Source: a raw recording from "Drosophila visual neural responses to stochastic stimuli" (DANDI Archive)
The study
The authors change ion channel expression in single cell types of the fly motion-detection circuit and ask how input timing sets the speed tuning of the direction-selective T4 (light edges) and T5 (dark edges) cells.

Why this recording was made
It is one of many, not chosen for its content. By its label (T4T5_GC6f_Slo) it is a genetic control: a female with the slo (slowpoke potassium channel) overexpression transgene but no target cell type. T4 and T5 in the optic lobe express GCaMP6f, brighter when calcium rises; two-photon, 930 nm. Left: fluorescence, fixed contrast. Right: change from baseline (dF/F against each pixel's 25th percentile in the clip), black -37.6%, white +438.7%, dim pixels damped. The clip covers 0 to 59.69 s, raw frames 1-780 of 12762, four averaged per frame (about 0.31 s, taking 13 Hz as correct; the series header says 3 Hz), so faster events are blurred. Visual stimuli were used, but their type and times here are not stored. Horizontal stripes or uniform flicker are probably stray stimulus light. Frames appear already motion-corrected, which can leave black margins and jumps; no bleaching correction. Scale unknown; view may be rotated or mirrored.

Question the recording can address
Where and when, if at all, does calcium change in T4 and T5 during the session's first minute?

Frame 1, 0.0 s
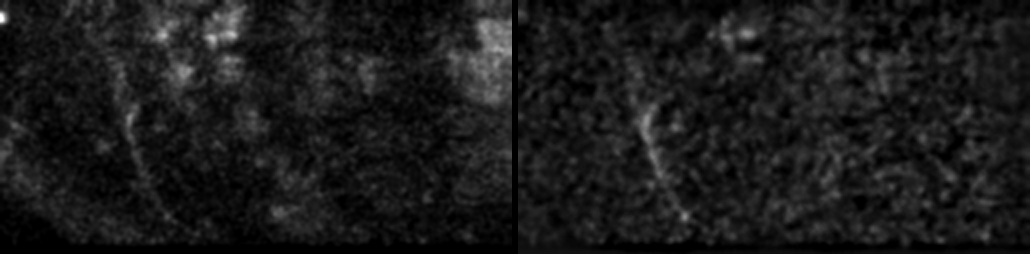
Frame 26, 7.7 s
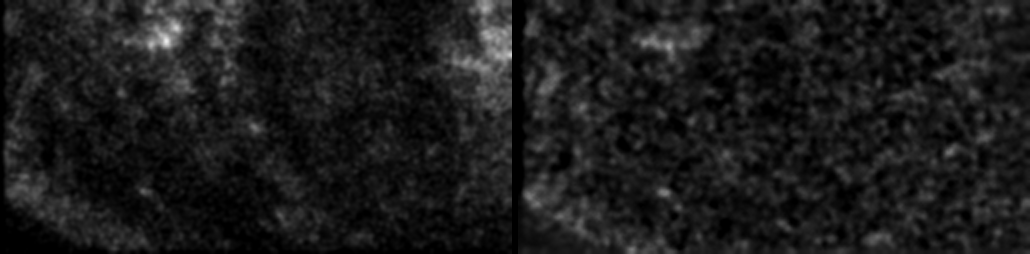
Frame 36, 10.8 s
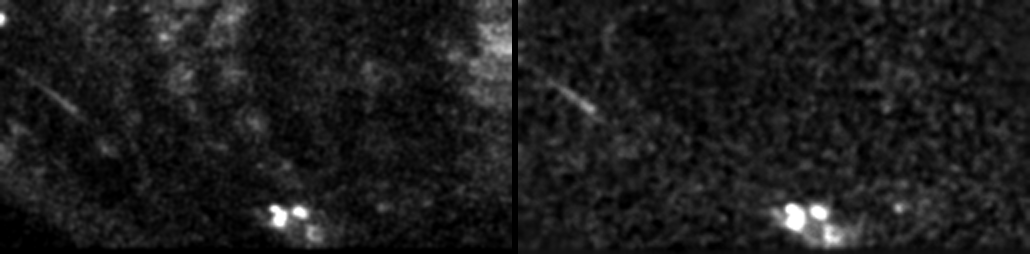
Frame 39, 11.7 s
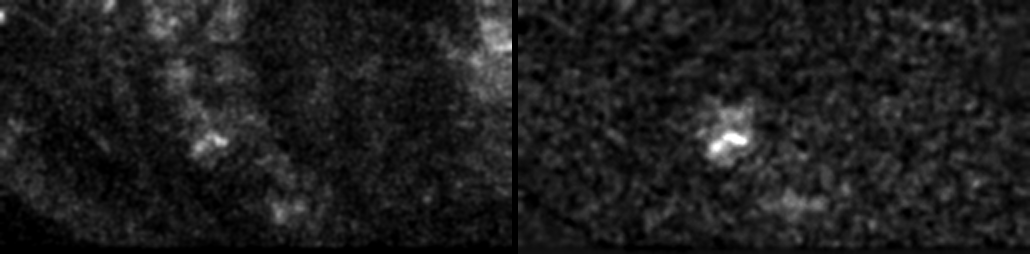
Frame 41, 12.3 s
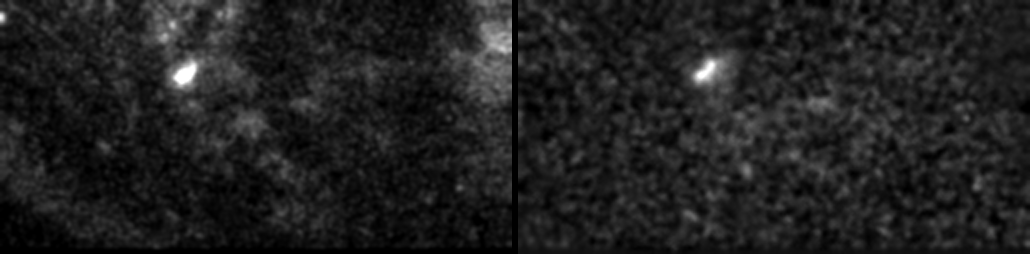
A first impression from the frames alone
Curved-neurite and tissue-margin brightening falls in the dark phase of the screen, with hooked-neurite events about 24 s apart. Seen: the hooked neurite brightens near 8.3-8.6, 32.3 and 56.3-57.2 s, about 24 s apart and about 1.5-2.5 s before each probable bright-edge round. The kinked neurite brightens near 28.9 and 52.3 s, also about 23-24 s apart and about 6 s after each probable dark-edge round. The frames shown from the two bright phases (about 15-22 and 37-45 s) contain no such neurite. My notes called these events movement, but random movement would not be expected to follow the light cycle. Inference: the fly may move or shift its brain in a light-dependent way, the neurites may carry a real luminance-linked calcium signal, or lower stray light may change registration. Against strict locking: one jolt occurred in the bright phase (17.2 s), the neurite at 0 s does not fit the interval, and there are only two or three repeats.

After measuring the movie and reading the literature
Thin fibres brighten as the screen lightens
In one fly a thin fibre beside the motion-detecting nerve endings brightens three times, 24 seconds apart, each time just as the screen starts to get lighter; this is probably an ordinary response to the visual stimulus, but a small stimulus-triggered brain movement is not ruled out.

Limits first. The test that would settle the cause, a structural channel or depth measurement over the whole session, cannot be run, and a test with no timing selection is not significant in this fly alone (5 of 19 fibre frames near light onset, p = 0.17).

T4 and T5 cells have terminals in the lobula plate and cell bodies in a rind, joined by thin fibres (established knowledge). The first reader saw such fibres and the tissue rim brighten about 24 s apart.

Those events are real. A filter matched to the hooked fibre finds three strong events, at 8.6, 32.6 and 56.6 s, with self-correlation 0.78 at 24.0 s. The kinked fibre has two in-cycle repeats plus one at clip start. The rim flares five times.

The light description needs correcting. All six movies share a rise-and-fall stray-light cycle of about 24 s, as bright and dark edges crossing a screen would give (inference). All 11 hooked-event frames lie on rising light, at its foot. Avoidance of the bright half is not significant (p = 0.12).

Other flies give partial support. Selected fibres peak at 7.4, 31.4 and 55.7 s in rec_15982547 and at 8.0, 32.3 and 56.3 s in rec_15982224. Without selection, 22 of 86 fibre frames from six movies fall in the onset window against 10.5 expected (p = 0.02, window chosen afterwards); alone, rec_15982547 is significant (10 of 19, p = 0.02), rec_15983434 borderline (3 of 6, p = 0.05), rec_15982224 not (4 of 22), and rec_15982953 has none. Only 9 of 86 fall in the bright plateau. Fibres therefore tend to fire around edge times, not all at light onset.

Calcium or a stimulus-evoked twitch? In this fly the rest of the image matches its reference normally during events, and nearby neuropil lights with the fibre in two others. Against this, the upper hooked fibre lies 1-7 px off the resting ridge, the rim edge moves 1-2 px, and in rec_15982224 bright spots near the fibre dim at 32.3 s. I put calcium at about 62% and evoked movement at about 32%.

Processing: four-frame averaging and the dF/F baseline cannot create a 24 s rhythm, but averaging hides fast jolts, prior registration can slide fibres in and out of view, and a 60 s excerpt gives only two to three cycles.

The source paper could not be read. The nearest paper opened, PMC13211874, starts T4/T5 recordings with moving ON and OFF edges and measures terminals. What remains new is small: fibres and rind beside the terminals also change at edge times, cause untested.

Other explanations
1) Stimulus-evoked brain or body movement bringing fibres and rim into focus: about 32%, higher for the margin. For: the evidence listed against the main reading, 1-2 px edge movement, small shifts near 7.7 and 57.5 s, and low control correlation in rec_15982547 at 31.4 s (3rd percentile) and rec_15982224 at 32.3 s (9th). Against: normal control correlation in this fly, and the 17.2 s jolt lit no such fibre.
2) Random movement unrelated to the stimulus: about 4%. Against: 24.0 s repetition and the pooled excess; for: only 3 events here and p = 0.17 unselected.
3) Stray light or registration changing with light: about 2%. Stray light is broad and low during events; the neurite changes locally.
4) Off-target wide-field neuron responding to light onset: about 12%, overlapping the main reading. For: fixed hooked phase while terminal rounds reverse order. Against: cells viewing the screen border could do the same.

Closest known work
Nearest opened: PMC13211874 (passages). T4/T5 recordings always begin with ON and OFF edges moving in four directions to select axon-terminal ROIs; T4 respond to light onset, T5 to offset; motion corrected. Same: cell class and probably the kind of opening stimulus. Differs: T4/T5 signals in the passages read are from terminals; cell-body responses there are for C2/C3. What is left as new is only that fibres and rind beside the terminals change at edge times in raw data.
PMC5047565 (passages): T4/T5 terminal calcium maps in the lobula plate; no fibre or soma signal in the passages seen.
PMC5582866 (not opened, abstract): T4 ON, T5 OFF.
PMC12214772 (not opened, abstract): brain motion confounds fluorescence.

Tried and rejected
Strict dark-phase rule: not significant here (p = 0.12), and 0.14 and 0.45 of fibre frames in the other two flies are in the bright half. My first claim that movement was refuted by nine events in a 1.5 s phase window is withdrawn as too strong: those ROIs were selected, and the unselected test is weaker. My first claim that the hooked fibre brightens in place is narrowed to its lower part.

Lag controls: pixels with r > 0.5 between cycles peak at 24.0 s in this fly (6.2% against 0.02-0.7%), rec_15982547 (5.7% against at most 1.8%) and rec_15982953 (3.0% against at most 1.4%), weakly in rec_15982224 (1.5% against 1.2%) and rec_15983434 (0.6% against 0.4%), and not in rec_15982751 (1.6% against 3.1% at 26.5 s). Bright-spot focus gauge: inconclusive, because the spots vary by 6-28% anyway. Two ROIs (19 px in rec_15982547; negative baseline in rec_15982224) were not used.

Not possible here: the full 12762 frames, stimulus times, a structural channel, z position.

